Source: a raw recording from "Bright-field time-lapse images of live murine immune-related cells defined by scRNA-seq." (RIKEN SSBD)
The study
The depositors filmed single live mouse cells in bright field, then isolated each with an automated cell picker and assigned its type by single-cell RNA sequencing. One set covers three cell lines; the other covers primary peripheral blood mononuclear cells (CD4+ T, CD8+ T and B cells).

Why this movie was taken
It is one of many in the blood-cell set, which pairs each cell's images with a sequencing-defined type. It was not chosen for an event and may be uneventful. It shows one primary CD4+ T cell; no treatment, stimulus or control is recorded, and medium, temperature and substrate are unknown. Single panel, Nikon Ti2-E, 20x objective, one focal plane, no fluorescent marker: grey level is optical contrast and depends on focus. 30 frames, 1 min apart, 0 to 29 min. The field is 32 x 32 µm, enlarged 4x to 400 x 400 pixels (0.08 µm per pixel, original 0.32), so fine detail is interpolated. Contrast is fixed; no frames were dropped or averaged. The crop appears re-centred on the cell in each frame (inferred), so travel cannot be read from position.

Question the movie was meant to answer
What do the outline, size and internal bright-field texture of this cell look like over 29 min, and do they change?

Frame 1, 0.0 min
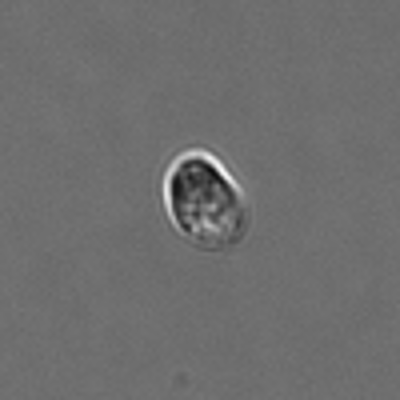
This CD4+ T cell already looks polarised rather than resting as a sphere: it is an ovoid about 8 by 6 µm, within the usual range for a small mouse lymphocyte. One end is blunt and strongly rimmed, which could reflect a thick, steeply curved body. The other fades into a faint margin, probably a thinner, flatter region spread by cortical actin. Tilt or lighting could contribute, since a rounder CD4+ T cell in the same image set also shows a rim that is brighter on one side.

In T cells generally, a large nucleus fills most of the volume, leaving a narrow shell of cytoplasm with mitochondria and vesicles. Under the membrane, actin polymerisation pushes the front out while myosin II contracts the rear, letting the cell crawl and scan other cells for antigen. Here the mottled interior mixes chromatin and organelles, and without a marker no nuclear boundary can be assigned. The grainy bright spots lie toward the faint end, but one-sided lighting could produce that, so they do not show where organelles are.

The outline, with no blebs or swelling, fits an intact cell. The next 29 minutes will test whether this asymmetry is a stable shape or an actively remodelled one. A single frame cannot say which end leads.

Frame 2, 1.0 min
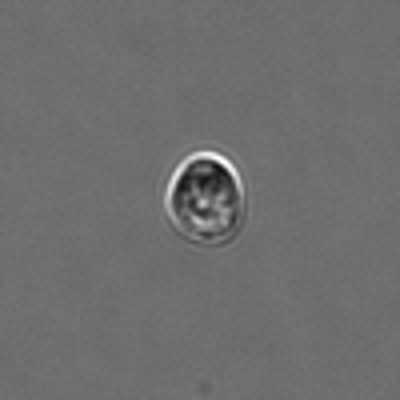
The CD4+ T cell is remodelling its outline within a minute, so the initial asymmetry was not a fixed shape. It has drawn in the faint corner and become a more compact egg, about 7.5 by 6.5 µm, and its straight flank now bows outward. Probably cortical actin there lost its push while myosin II tension rounded the cell up. A loss of cell volume is not needed, because a cell that shortens in the plane can thicken out of it, and a roll or tilt of the whole cell could give much the same change.

The blunt end keeps its strong rim, so the front–back difference has weakened without vanishing. Inside, the mottling has rearranged, with a bright spot now near the centre. Organelles may have shifted as the cortex deformed, but rotation or a focus change could bring different structures into view. The continuous margin still shows no blebs, and which end leads remains open.

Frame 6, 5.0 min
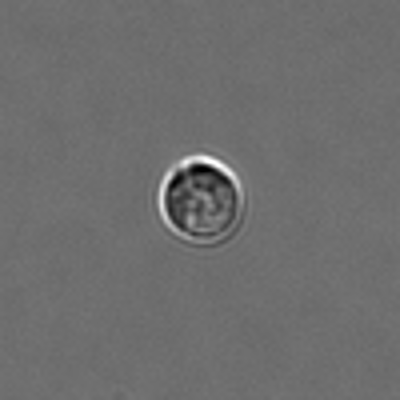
The CD4+ T cell has lost most of its egg-shaped polarity and rounded to about 7 µm across, but its edge stays active. The end opposite the blunt pole, which had a faint margin, now has a clear, evenly curved rim, as expected if cortical tension had pulled in a flatter region, though a tilt of the cell would also sharpen it.

The rounding was not smooth. At 2–3 min the shoulder beside the blunt end swelled into a pale corner outside the dark, granular body; by 4 min mottled contents reached into it, and by 5 min it was gone. This is probably a brief protrusion, either actin-driven or a small pressure-driven bleb that cytoplasm then filled; one frame per minute cannot separate them. A small notch now interrupts the rim on the other side of the blunt end, perhaps a fold where neighbouring cortex pulls unevenly.

The cell was not staying in place. Against the faint background texture it moved about 7 µm since 1 min, broadly toward the side of that shoulder and with one backward minute. Passive transport in the medium could add to this, so the movement alone does not prove crawling.

The brightest internal patches have given way to finer mottling, which rotation or focus could also produce. Protrusions that switch sites suggest probing without a settled front.

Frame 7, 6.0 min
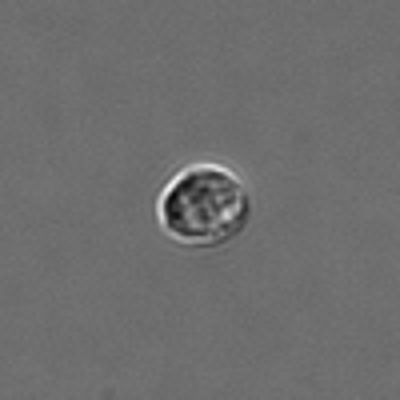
The CD4+ T cell breaks its round shape again within a minute, so the rounding at 5 min was a pause in remodelling rather than a return to rest. It is now a lopsided oval of about 7.4 by 6.6 µm, with a new weak side roughly opposite the earlier notch. There the strong rim stops abruptly, and a pale crescent with a thin dark margin lies outside the granular body, as expected of a lower, thinner fringe. Cortical actin has probably pushed out a small lamella, though a shallow bleb, or the whole cell tilting or rolling, could look similar.

The notch is gone and that flank has straightened, which would fit cortical tension evening out a fold. The strong rim still faces the same side of the field, with its brightest part shifted only slightly, so it is weak evidence for a new thick edge; the new long axis rests on the outline. A bright patch and small granules sit just behind the fringe, but the side away from the strong rim has been brighter inside before, so lighting or refraction at the changed edge is at least as likely as organelles moving there. This supports probing without a settled front.

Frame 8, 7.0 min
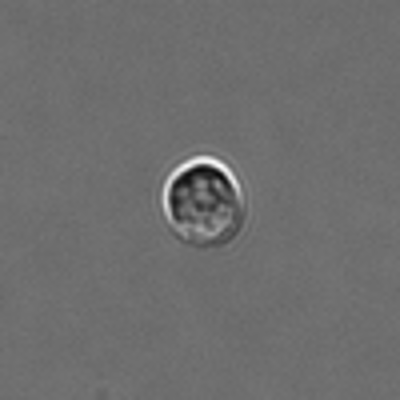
The CD4+ T cell keeps and broadens its fringe: the weak side that appeared a minute ago has widened into a broad, low-contrast end. The cell is still about 7.5 by 6.6 µm, but its outline is now longest along a direction roughly 50° or more from before. Probably actin-driven spreading extended sideways along the cortex while myosin II tension kept the rest of the body rounded. With the overall size nearly unchanged, this looks like redistribution rather than growth. Rolling or tilting of an already asymmetric cell could produce much of the same change.

A strong, smooth rim caps the pole opposite the fringe, but the rim has faced this side of the field whatever the cell's shape, so lighting may contribute and it does not by itself mark a thick rear. Rounded pale patches separated by darker material fill the capped body, with a paler granular zone toward the fringe. Neither nucleus nor organelles can be identified without a marker, and uneven lighting could produce the paler zone.

The cell travels only about 1 µm this minute, so the fringe is not yet matched by advance. A fringe lasting across two frames slightly weakens the idea of purely fleeting probing; whether it becomes a stable front is still open.

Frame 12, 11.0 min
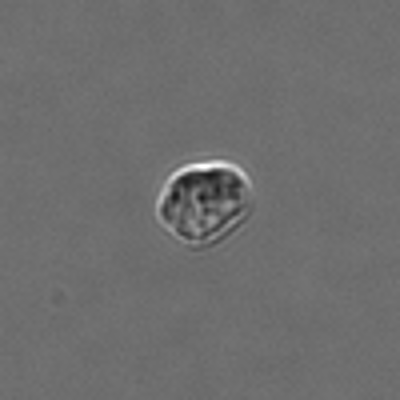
The CD4+ T cell has lost its broad fringe and reshaped abruptly, so the two-ended organisation of 7 min was not a settled front. The fringe narrowed at 8 min, spread again at 9 and gave way to a defined rim by 10, while the capped pole tapered to a blunt cone. By 11 min the cell is angular, about 8 by 7 µm, with a shallow dent in the former cap and a straight flank where the fringe had been.

Straight edges between corners suggest cortex under tension, probably from myosin II pulling between sites where actin pushes or the membrane adheres. A roll or tilt could contribute, but would not easily make a rounded cell angular and dented.

The cell also travelled. A speck outside it and the faint background texture shift broadly together, so the cell is moving through the field rather than the speck drifting past it: about 10 µm toward the fringe side from 7 to 10 min, then 4 µm in a direction turned by roughly 80°. Fringe-first movement followed by a turn as the fringe vanished fits crawling, but round, unpolarised cells in this image set are also carried across their fields, so passive transport may contribute. Interior mottling is finer and streakier, perhaps from contents deforming with the cortex or from a focus change.

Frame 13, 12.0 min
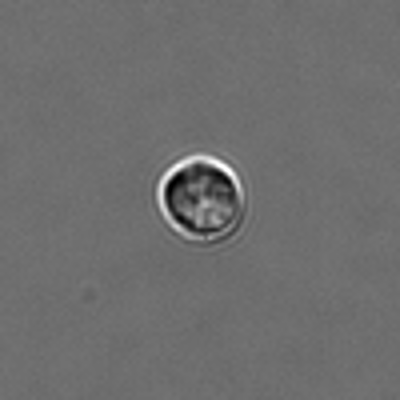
The CD4+ T cell has rounded up within a minute, undoing the angular shape: the corners and straight flank are gone, the former dent now bulges into a low peak, and the outline is about 7 µm across. The cortex has probably released its uneven pull, perhaps as an adhesion or actin-pushed corner let go, so more uniform myosin II tension could draw the cell toward a sphere. A thicker bright rim with a dark band inside fits a taller, steeper-sided cell, although a focus change could strengthen both.

Rounding is incomplete. The rim stays weaker along the former fringe flank, and a tiny notch beside it may be a leftover fold. The streaks have become broader pale patches, as rounding, rotation or focus could each produce.

The cell has moved another 2 µm or so, continuing the heading it took up between 10 and 11 min rather than reversing it. It has therefore turned away from the old fringe side and kept going as it rounded, although passive transport could also carry a rounded cell.

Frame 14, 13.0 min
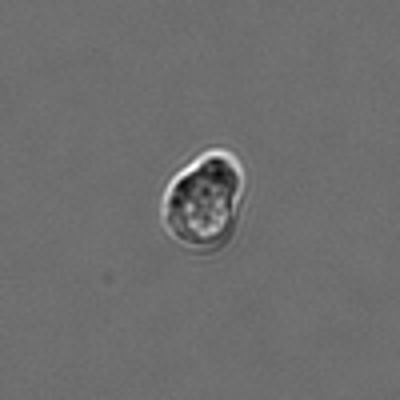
The CD4+ T cell has swung from nearly round to strongly polarised within a minute, so rounding was again only a pause. The low peak seen at 12 min has grown into a narrower, dark-filled lobe with a strong rim. A waist now separates it from a broad, faint-rimmed end, and the cell measures about 8 by 6 µm. Probably a contracting myosin II cortex narrows the waist while actin-driven spreading thins the broad end, where a faint crescent again lies outside the granular body. A pear-shaped cell tipping over from an end-on view could look similar.

Bright patches lie in the broad end, but the side away from the strong rim has looked brighter throughout, so they do not show that contents moved there.

Against the background texture the cell moves about 3 µm in a direction almost directly away from the lobe, so the lobe trails, as a uropod does in crawling T cells. Passive transport remains possible, and one minute does not make the lobe a settled rear.

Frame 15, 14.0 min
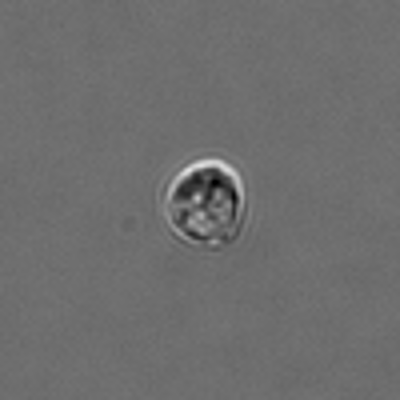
The CD4+ T cell has pulled its lobe back into the body within a minute, so the pear shape was another transient polarised state. The waist is gone on both flanks and the outline is now a blunt egg about 7.3 by 6.3 µm. Probably myosin II contraction drew the lobe in, as crawling T cells retract their rear, though a pear-shaped cell tipping towards end-on would also shorten and lose its waist. A strong rim still caps the former lobe end, but it has faced that side of the field throughout and cannot by itself show that the axis survived.

The pale crescent at the opposite end has mostly gone. The rim there is broken by a bright spot beside a small dark-filled bulge, perhaps a fold next to a leftover or new protrusion.

The cell advances about 5 µm this minute, broad end first, with the former lobe end behind. Speck and background texture agree closely, so this is movement of the cell rather than of the speck. Retraction of the trailing lobe during advance strengthens the guess that it was a rear; passive transport of the whole cell is still not excluded.

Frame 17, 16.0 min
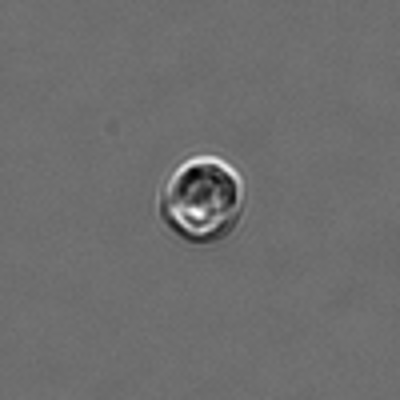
The CD4+ T cell has kept one heading since 13 min, its most persistent polarity so far, while rebuilding its broad end. By 15 min the notch and small bulge there had smoothed into a wide base and the capped end had narrowed, giving a rounded triangle. By 16 min the cap is rounder, and a dark crescent up to about 1 µm wide wraps the broad end outside a bright, V-shaped inner edge. A lamella could lie there, but round, non-spreading cells in the same image set show a similar dark rim with a bright inner edge as their focus changes. The crescent is therefore more likely a steep edge at a different height or focus, and the bright patch behind it light bent by that edge rather than gathered organelles.

The cell has moved about 4.7 and then 3.9 µm in these two minutes, again broad end first, making three successive minutes on a nearly straight course. This favours the broad end as the front, although passive transport could also give a straight course. The 14 min note's "transient" fits the lobe, but not the direction of travel.

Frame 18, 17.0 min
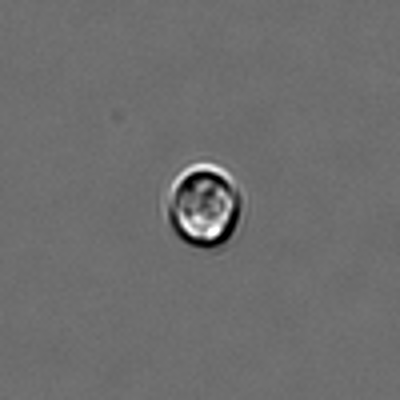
The CD4+ T cell has smoothed into a compact oval of about 7 by 6 µm, losing the shoulders of the broad end. Its outlined area is only about 5% smaller than a minute ago, so this is rounding of the contour rather than a large contraction of the footprint. Probably myosin II tension evened out the shoulders, and no loss of volume is needed.

The more striking change is in edge contrast. The dark crescent around the broad end has deepened and now extends along both flanks, with a bright arc around the opposite pole. A steeper-sided cell would fit this, but so would a focus change or the cell lifting slightly, and round cells in the same set show a similar pattern without protruding. The bright inner patches beside the crescent are likewise probably refraction.

The cell moves less than 2 µm further, still with the broad end first, so its advance has slowed as it smooths and compacts.

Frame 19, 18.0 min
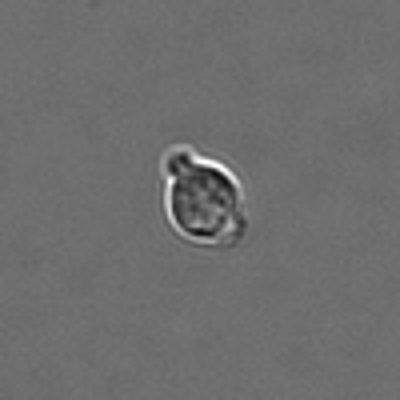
The CD4+ T cell has switched within a minute from a compact oval to its clearest two-ended shape so far, about 9 µm from tip to tip, with an outlined area about 20% larger. A knob roughly 2 µm wide now projects through a narrow neck beside the formerly capped end, while a thin, faint fringe has spread at the opposite pole. Together they resemble the uropod and leading lamella of crawling T cells: myosin II probably squeezes the neck while actin pushes the fringe. A crawling CD8+ T cell in the same image set shows a similar knob, usually trailing. The knob here could instead be a bleb, although its dark, structured contents fit a filled protrusion better.

The cell moves about 8 µm this minute, its fastest step so far, fringe side first and knob behind. Speck and background texture both show it. T cells in lymph nodes average above 10 µm/min (PMC4865483), so the speed is plausible for crawling, though passive transport could add to it.

The dark crescent and bright patches of 17 min have vanished, so they probably reflected the cell's height, tilt or focus rather than a lamella or gathered organelles.

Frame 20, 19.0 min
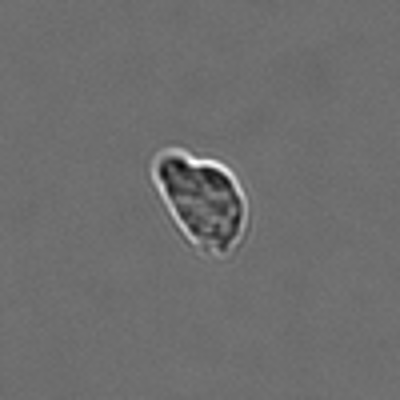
The CD4+ T cell has kept its long axis but redistributed its bulk along it, becoming a slimmer wedge about 9.7 by 6 µm. The neck behind the knob has opened: one flank now runs almost straight from knob to body, while an indentation remains on the other. The knob is now a broader lobe filled with the same mottled material as the body. Probably the myosin II constriction relaxed on one side and cytoplasm moved into the lobe, though a roll could hide the second indentation.

At the opposite pole, the faint fringe has given way to a narrow, dark-tipped end with a broken rim. The fringe may have folded or retracted there, or tilted out of view.

A broadening lobe opposite a tapering tip might suggest a reversal, but the direction of travel does not support one. Against the background texture the cell moves another 7 µm along its long axis, tapered tip first and lobe behind, even though the speck has left the view. This keeps the lobe as a trailing, uropod-like end, while leaving open whether the tip carries a lamella. Cross-wise interior streaks may reflect contents deforming with the cortex, or a focus change.

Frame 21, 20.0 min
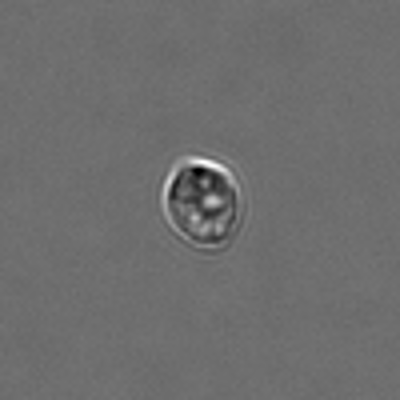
The CD4+ T cell has withdrawn both ends within a minute, collapsing from the 9.7 µm wedge to a compact egg of about 7.4 by 6.2 µm, with an outlined area roughly a fifth smaller. The lobe and its indentation have merged into the body, leaving only a slight corner, and the tapered tip is now a smooth, closed curve. Probably actin-driven extension stopped while myosin II tension spread more evenly around the cortex, rounding the cell and making it taller, though tipping toward end-on could contribute. This fits the extend-and-round cycles seen at 11–12 and 13–14 min.

The shape collapses but the heading does not: the cell moves about 4 µm in nearly the same direction as at 19 min, so the former lobe end is drawn in from behind. That is what rear retraction would do, although passive transport could also keep a rounded cell moving.

The rim is strongest near the former lobe and faint along one flank, but its bright side has stayed put in the field. Inside, the streaks have given way to rounded bright spots, the largest near the centre. Contents may have relaxed as the cell shortened, but greater height or altered focus could also produce these spots, so they cannot be called vesicles or chromatin.

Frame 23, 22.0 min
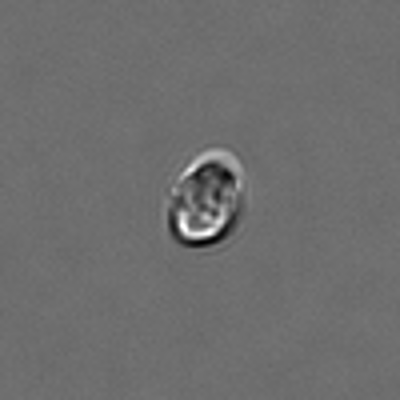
The CD4+ T cell re-polarises in two steps, so the compact egg at 20 min was another brief pause. By 21 min the strong-rimmed side beside the former lobe had drawn to a point, giving a teardrop, while the opposite base became broad and faint-rimmed. By 22 min the cell is a narrower oval of about 8.5 by 5.8 µm, and the point has broadened into a smooth pale cap roughly 1 µm deep.

The cell moves about 8 µm over these two minutes, base first, with the point and then the cap behind. The cap shows no mottling, as expected of a protrusion that excludes organelles. Its trailing position makes a leading actin-rich lamella less likely than a bleb not yet filled with cytoplasm, or rear membrane left behind as the body contracts forward. If the travel is passive, a lamella remains possible. Myosin II tension along the flanks may have narrowed the body.

The pole opposite the cap again has the dark crescent around a bright inner edge seen at 16–17 min. Because round cells in the same set show a similar pattern, and the bright rim has kept to one side of the field throughout, this contrast does not by itself show a tilted cell or a lamella.

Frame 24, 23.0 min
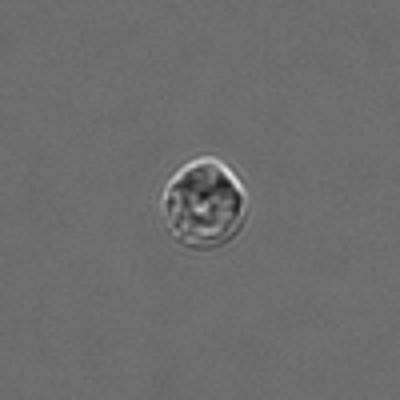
The CD4+ T cell has lost its pale cap within a minute and broadened into a rounded body with one blunt corner, about 7.5 by 6.9 µm. Only a narrow rim remains at the capped pole, and mottled contents now lie close behind it. Either the cap was withdrawn, or cytoplasm filled a bleb as its cortex re-formed; one frame per minute cannot separate them.

Two nearly straight sides meet at the corner, which probably marks where actin still pushes or the membrane adheres while myosin II tension pulls the neighbouring cortex taut. The body has widened by roughly half a micrometre, as expected if squeezing along the flanks eased and it spread or sank, though a tilted cell levelling out would also look broader.

The cell advances about 3 µm with the corner still on its trailing side, so an adhesion dragging there is a reasonable guess. The opposite pole's dark crescent and bright inner edge have given way to faint, fine contours, supporting height, tilt or focus as their cause. The corner keeps the axis of 21–22 min, so this is incomplete rounding, not a return to rest.

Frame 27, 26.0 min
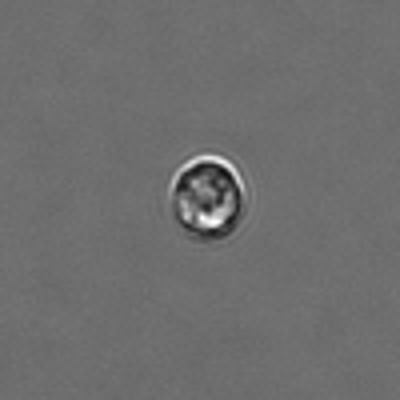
The CD4+ T cell has rounded more completely than at 23 min and then stayed compact, interrupted by one small, short-lived change at its edge. By 24 min its corner was gone and the outline was nearly circular, about 6.5 µm across; by 26 min it is a smooth oval of about 7 by 6 µm. Probably the push or adhesion holding the corner let go, so even myosin II tension could make the cell taller and its footprint smaller without any loss of volume.

Rounding did not stop it travelling. It moved about 12 µm in these three minutes, roughly 4 µm/min and as fast as in several elongated states. A nearly round cell moving steadily could be pushing with its hidden lower surface, rolling, or being carried passively, so travel and shape polarity need not share a cause.

At 25 min the margin opposite the capped pole faded on one side around a pale, smooth patch about 1–1.5 µm wide, which closed within a minute. It lay to the side of the heading and may have been a brief actin-rich protrusion or a shallow bleb, although tilt could imitate it.

The dark crescent and bright inner edge return at 24 and 26 min but weaken at 25, in step with compactness or focus. The bright cap keeps its side even when the cell is round, so uneven illumination probably contributes.

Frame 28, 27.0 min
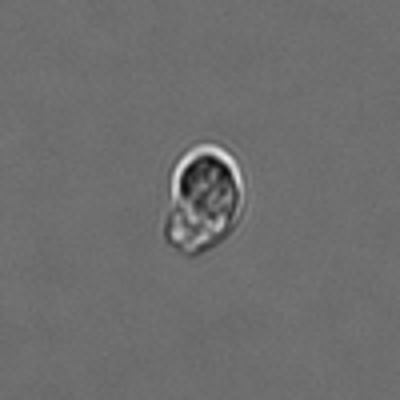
The CD4+ T cell has broken out of its compact state within a minute, stretching to about 9 by 6 µm, with about a quarter more outlined area, and regaining two distinct ends. A broad lobe now projects opposite the capped pole and to one side. A sharp notch marks its junction with the body on one flank, while the other flank runs smoothly into it. Probably the cortex yielded or actin pushed there, while myosin II tension pinched the notch. The larger footprint fits a tall, rounded cell lowering as it lengthens, without growth, although tipping could expose a lobe already present.

Mottled contents fill the lobe to its edge, so it is neither a thin lamella nor an empty bleb. The sustained travel of the previous minutes nearly stops here: the cell's centre shifts less than 2 µm, much as the lobe's own extension would shift it. Because the lobe projects sideways to the earlier heading rather than behind it, an established uropod is unlikely; a cytoplasm-filled protrusion in a new direction fits better.

The bright inner edge has split into separate patches as the cell lengthened, again linking it to compact shape or focus. The one-sided notch recalls 19 min, supporting repeated extend-and-round cycles.

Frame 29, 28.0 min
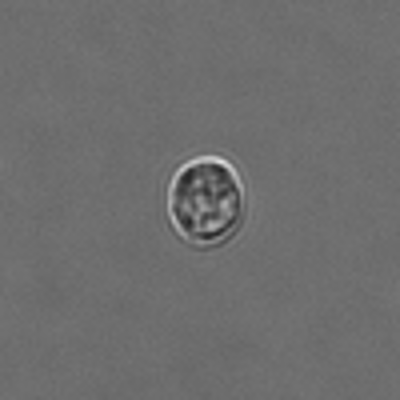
The CD4+ T cell has taken its lobe back into the body within a minute, shortening from about 9 µm to a smooth oval of roughly 7.5 by 6 µm. The notch is gone and both flanks now curve evenly. Probably the local actin push or weak cortex behind the lobe gave way to more even myosin II tension, which returned the lobe's contents to the main body. With width little changed, the cell has probably become taller rather than lost volume, although tipping toward end-on could hide a lobe. The cell's centre also recoils by about 2 µm, back to where it was at 26 min, so the extension and withdrawal gained no ground. A lobe lasting about a minute, without advance, fits a filled, short-lived protrusion better than a stable uropod.

A bright rim now almost encircles the cell, with the dark crescent lying inside it at the pole opposite the cap. It is still brightest on its usual side, so a change in focus or cell height may be acting on top of uneven illumination. Interior patches are spread more evenly, as mixing, rotation or focus could each produce.

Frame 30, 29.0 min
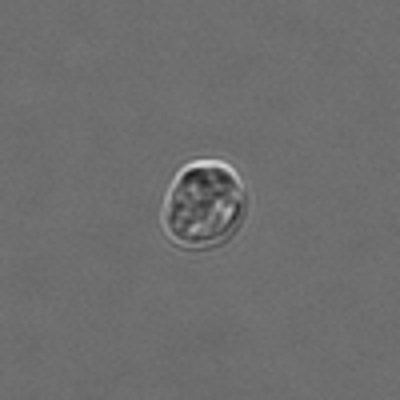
The CD4+ T cell begins to lose its even oval within the last minute, broadening away from the capped pole into a blunt, lopsided egg of about 7.5 by 6.5 µm. One flank has straightened and slants outward to the wider base, while the rim on the other breaks at a small pale patch, near where the cap ends. Probably the cortex has relaxed or actin is pushing at the base while myosin II keeps the capped end narrower, although a slight roll could look similar. No lobe or lamella has formed and the cell moves less than 2 µm, so this may be an early extension or simply spreading.

The cap's rim is strong again and the bright inner patches lie beside the dark crescent, a pattern that height, focus or illumination could each influence.

Over 29 min the cell stayed intact but repeatedly extended and rounded, its longest dimension ranging from about 7 to 9.7 µm, without a lasting front shape. It nevertheless travelled about 68 µm net across the field, most of it between 7 and 26 min. The shape cycles fit active cortical remodelling; their trigger, and how much of the travel was crawling rather than passive transport, remain unknown.

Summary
This CD4+ T cell kept remodelling its surface, alternating between extended and compact shapes, while travelling across the field. In T cells generally, actin pushes the membrane out while myosin II tension rounds the body or squeezes its rear; that balance probably acts here, though neither protein was labelled. The ovoid at 0 min had rounded by 5 min. It then formed a broad fringe (6–9 min), became angular and dented (11 min), rounded (12 min), grew a lobe (13 min), withdrew it and compacted by 17 min. It stretched to 9–9.7 µm at 18–19 min, collapsed at 20 min, formed a smooth cap at 22 min and rounded at 24–26 min. Another lobe came and went at 27–28 min, and the cell was broadening again at 29 min. Background texture shows about 68 µm of net travel, slow and wandering until 7 min, about 4–5 µm/min from 12 to 26 min, then nearly stopped. The lobes of 13 and 18–19 min and the cap of 22 min all trailed, as a rear would. Passive transport remains possible, because round cells in other movies of this set are carried 60–300 µm. The cell stayed intact throughout.

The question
The movie answers the question partly. Outline clearly changes: ovoid at 0 min, angular at 11 min, compact oval at 17 min, capped oval at 22 min and lopsided egg at 29 min. The longest dimension ranges from about 7 to 9.7 µm and the outlined area fluctuates, with compact states slightly smaller in the second half; volume cannot be measured from one plane, so growth or shrinkage cannot be judged. Texture also changes, from mottled to streaky (11 min) to bright-edged (17 and 22 min), but its biological cause is unresolved. The bright rim stays on one side of the field, and the brighter interior on the other, in all 30 frames despite reshaping. Lighting therefore probably contributes, and neither can define cell polarity or show where organelles lie.

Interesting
First, the cell repeatedly extended and rounded at intervals of a few minutes, yet kept a similar heading through several cycles and moved about 4 µm/min even when nearly round. In collagen, cytotoxic T cells show run-and-stop migration with shape oscillations about every 100 s (PMC9090490), which one frame per minute would undersample, so the apparent intervals may mislead. I am confident of the shape changes and of the travel within the field, but unsure how much was crawling: travel was small before 7 min and after 26 min, which argues against constant drift, but a loosely attached cell could be carried intermittently. Film every 2–5 s on ICAM-1 versus a passive coating, with beads on the substrate and in the medium and mild myosin II or Arp2/3 inhibition.

Second, protrusions differ: the 22 min cap looks free of organelles, whereas the 18–19 and 27 min lobes are mottled. The 18–19 min lobe trailed a moving cell, as a uropod does, and a crawling CD8+ T cell in this set usually trails a similar knob. The 27 min lobe was withdrawn with no net advance. The cap also trailed, so a bleb or retracting rear fits better than a leading lamella; confidence is moderate for the difference, low for identity. Image F-actin, membrane and mitochondria together.

Third, the outlined area falls by about 15–20% within a minute as extended shapes collapse (19–20 and 27–28 min) and rises by 20–25% as they form (17–18 and 26–27 min). A dark crescent with a bright inner edge appears in some compact states, but also at 22 min in an elongated one, and in round cells of other movies, so focus or height may explain it. Whether the cell becomes taller or lifts off is uncertain. Test with z-stacks or tomographic phase imaging, plus interference reflection for contact.

